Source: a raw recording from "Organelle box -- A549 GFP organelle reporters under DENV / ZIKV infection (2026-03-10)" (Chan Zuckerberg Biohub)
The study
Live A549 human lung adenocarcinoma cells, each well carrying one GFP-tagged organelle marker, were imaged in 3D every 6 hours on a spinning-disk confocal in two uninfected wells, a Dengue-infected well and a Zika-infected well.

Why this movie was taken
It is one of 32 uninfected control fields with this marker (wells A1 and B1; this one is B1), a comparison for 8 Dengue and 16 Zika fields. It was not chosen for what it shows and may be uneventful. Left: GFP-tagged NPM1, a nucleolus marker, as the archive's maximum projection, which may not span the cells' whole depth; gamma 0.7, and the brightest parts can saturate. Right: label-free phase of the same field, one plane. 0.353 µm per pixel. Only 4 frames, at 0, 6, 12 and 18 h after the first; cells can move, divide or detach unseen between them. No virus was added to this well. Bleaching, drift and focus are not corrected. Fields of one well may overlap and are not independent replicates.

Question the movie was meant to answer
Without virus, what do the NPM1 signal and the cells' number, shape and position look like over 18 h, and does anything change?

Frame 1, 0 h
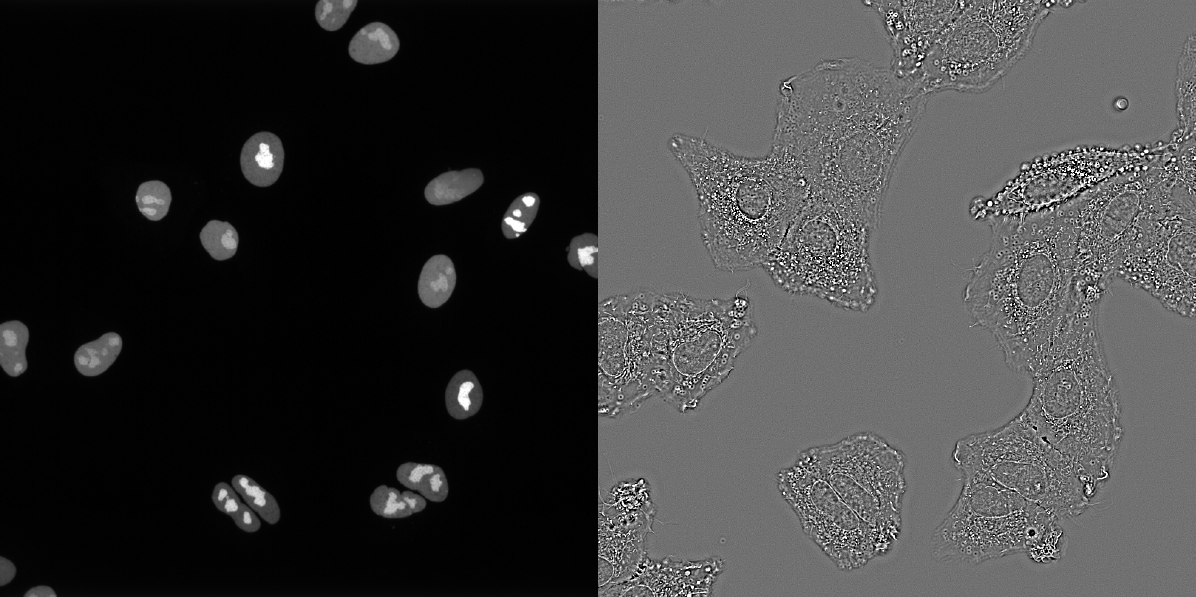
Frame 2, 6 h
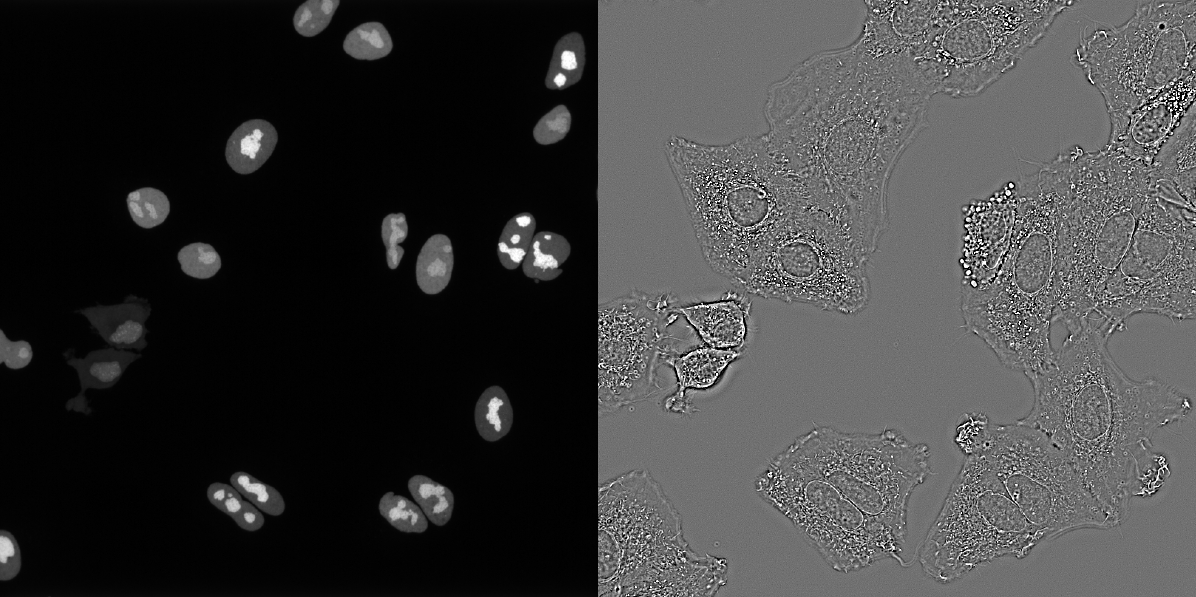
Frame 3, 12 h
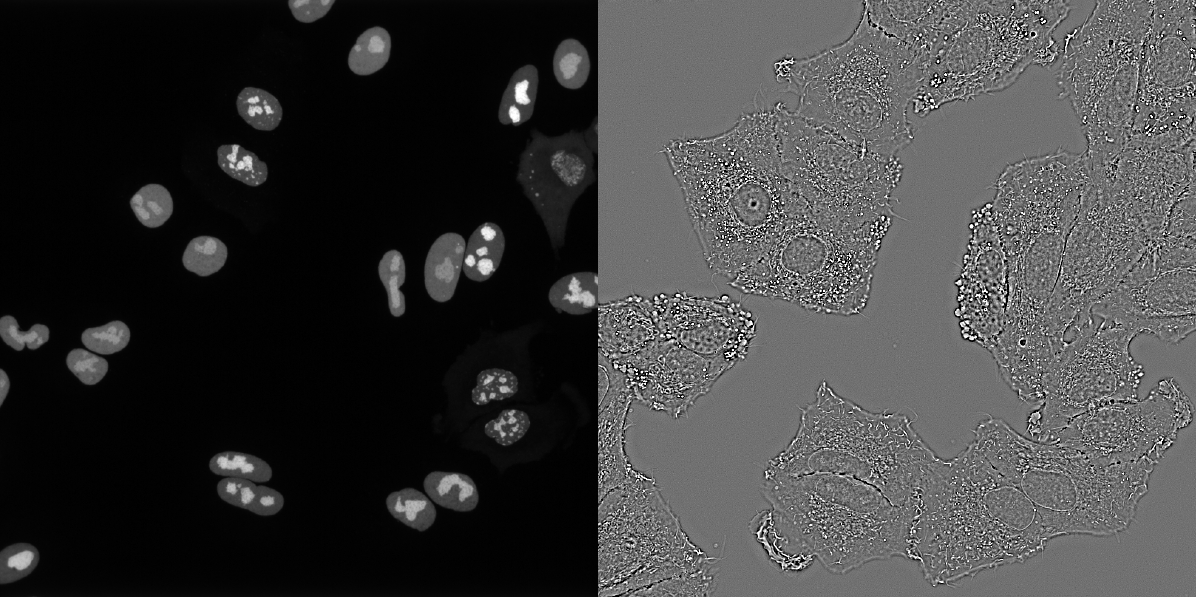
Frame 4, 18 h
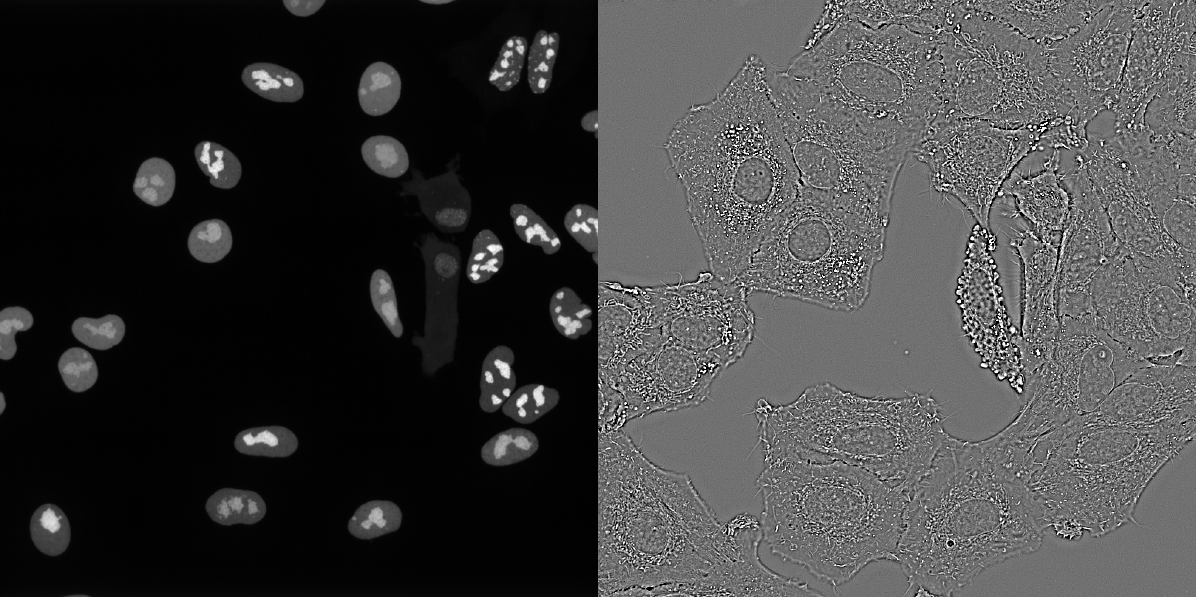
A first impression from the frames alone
Two apparently heritable states of NPM1 partition between nucleolus and nucleoplasm. Seen: some nuclei hold NPM1 in very bright nucleoli over a dim nucleoplasm, while others have nucleoli only about twice as bright as a brighter nucleoplasm. The notes put whole-nucleus signal as similar in both. Intermediates are few, followed nuclei keep their type, and probable daughters rebuild the type they replaced: left-island daughters weak, upper-island and lower-right daughters strong. Established: NPM1 condenses with rRNA through multivalent contacts, and its C-terminal region is needed for nucleolar retention. Inference: a property that survives complete nucleolar disassembly is more likely carried by the genome or a stable rRNA-synthesis state than by local history. Candidates are a mixed population of tagged alleles, altered NPM1, or stable differences in rDNA activity. It matters for the study because a weak-contrast cell could be mistaken for virus-induced NPM1 release. Saturation makes strong ratios lower limits.

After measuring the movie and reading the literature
NPM1 shows two lasting patterns in neighbouring cells
In these lung cancer cells the glowing nucleolar protein NPM1 is either strongly or only weakly gathered into nucleoli, a difference kept for 6-18 hours and rebuilt in five of five divisions we could follow (only one of them in a weak cell); why is untested, though a mixture of cells carrying different tagged proteins is the simplest guess.

NPM1 normally concentrates in the nucleolus, and its escape into the nucleoplasm is often read as nucleolar stress. In this uninfected A549 field, neighbouring nuclei show two patterns: bright nucleoli over dim nucleoplasm, or modest nucleoli over brighter nucleoplasm. After undoing the display gamma, 273 measurements from four uninfected fields form two modes, near 1.85 and 4.64, and only 6 lie between 2.3 and 3.0. Total nuclear GFP is nearly equal, so the protein is distributed differently. The mixture is present in 5 of 5 other fields opened, infected or not.

The pattern lasts. In 84 strict six-hour links, 81 keep class; two exceptions are one tracking swap and one nucleus sits on the cut. Two infected fields give 35 of 35. These links cover about half of usable nuclei and under-sample dividing cells. Followed by hand, 5 of 5 divisions rebuilt the mother's class, but only one mother was weak, and identities are inferred across gaps.

One case cuts both ways. A strong nucleus (6.1) read 1.7 six hours later, mottled and without discrete nucleoli, and was followed by daughters at 5.8 and 6.4. So ratio alone can mistake a pre-mitotic strong cell for a weak one, yet the strong pattern returned after dispersal. Nor are there simply two values: levels inside each class also persist (r=0.82 and 0.77), and cells sit beside their own type more often than chance, as clones would.

What carries the memory is untested. I favour, at about 60%, a mosaic reporter line whose lineages make different tagged NPM1 products. The weak ratio barely depends on expression, like a protein of fixed lower affinity, and the isoform B23.2, lacking the C-terminal end, is known to occupy nucleoplasm and nucleolus together. Against this, strong cells do show a ratio rising with expression, weak nucleoli are slightly fewer and rounder, and the record says nothing of how the line was made. A lasting nucleolar state acting on identical protein keeps about 25%. Maximum projection and clipping bias the absolute ratios but are unlikely to create two opposite shifts in touching nuclei; raw stacks were not available.

I found no report of two lasting NPM1 classes in one line; altered NPM1 partitioning less is known. The practical message needs no mechanism: in the four control fields 29-57% of nuclei have a low ratio that could be taken for NPM1 release. A virus comparison should follow each cell against itself or stratify by class, and exclude pre-mitotic nuclei.

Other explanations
1. Heritable nucleolar state acting on identical protein (about 25%). FOR: weak nucleoli fewer (mean 1.6 v 2.0), smaller (29% v 35% of nuclear area), rounder (solidity 0.89 v 0.85 mean), although lower contrast may cause this; expression level itself persists (r=0.88 strong, 0.71 weak). AGAINST: sharp bimodality. Phase test is inconclusive (nucleolus minus nucleoplasm 4.6 v 6.0 grey levels, SD 4-5.5).
2. Tagged/untagged allele dosage with mixed oligomers (about 8%). FOR: mutant and wild-type NPM1 alter each other's localisation (PMC5383266). AGAINST: simple dosage predicts unequal GFP.
3. Stress or cell-cycle phase as the main cause (about 5%). FOR: cell cycle does lower the ratio transiently (6.1 to 1.7; about 4 to 2.9; early G1 values). AGAINST: 35 weak-weak links with formed nucleoli in uninfected fields, a weak division rebuilding weak nucleoli; area unrelated to ratio within class (r=0.01, 0.12).
4. Projection or display artefact (about 2%). Maximum projection biases the absolute ratio and cannot give true 3D fractions, and clipping lowers strong ratios. It is unlikely to make the classes: types touch in one frame, and nucleoplasm and nucleolus shift in opposite directions. Not checked in raw stacks.

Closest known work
Nearest opened: PMC3902904 (passages read). Transient EGFP-B23 variants in HeLa; B23.1 mainly nucleolar, B23.2 in nucleoplasm and nucleolus, B23.3 with reduced nucleolar retention. Same: an altered NPM1 protein partitions less. Differs: designed constructs. Left as new: two persistent classes within one NPM1-GFP culture, rebuilt in 5 of 5 followed divisions.
PMC5383266 (passages read): C-terminal AML mutants and hetero-oligomers with wild type; differs, mostly cytoplasmic mutants by transfection.
PMC12075812 (passages read): imprecise repair in fluorescent knock-in; differs, other genes, RPE1, most positive cells correctly localised.
PMC5133708 (abstract only): acute stress releases NPM1 to nucleoplasm.
PMC5827731, PMC4786410 (abstracts only): NPM1 phase-separation mechanism.
Ten searches found no report of two lasting NPM1 partition classes in one line; this covers only open-access titles and abstracts.

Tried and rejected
Threshold choice (percentile ratio gave the same modes). Area as a proxy for cell-cycle age. Two apparent switches traced to one neighbour swap. Phase as an independent nucleolar measure: inconclusive. Long-lived dim cells without nuclear signal in uninfected2_0: some look vacuolated or dying, not used. Virus effect: weak fraction similar in two infected fields, too few to exclude a small effect. Strict links miss divisions; looking for missed cases found the transient 6.1 to 1.7 excursion.

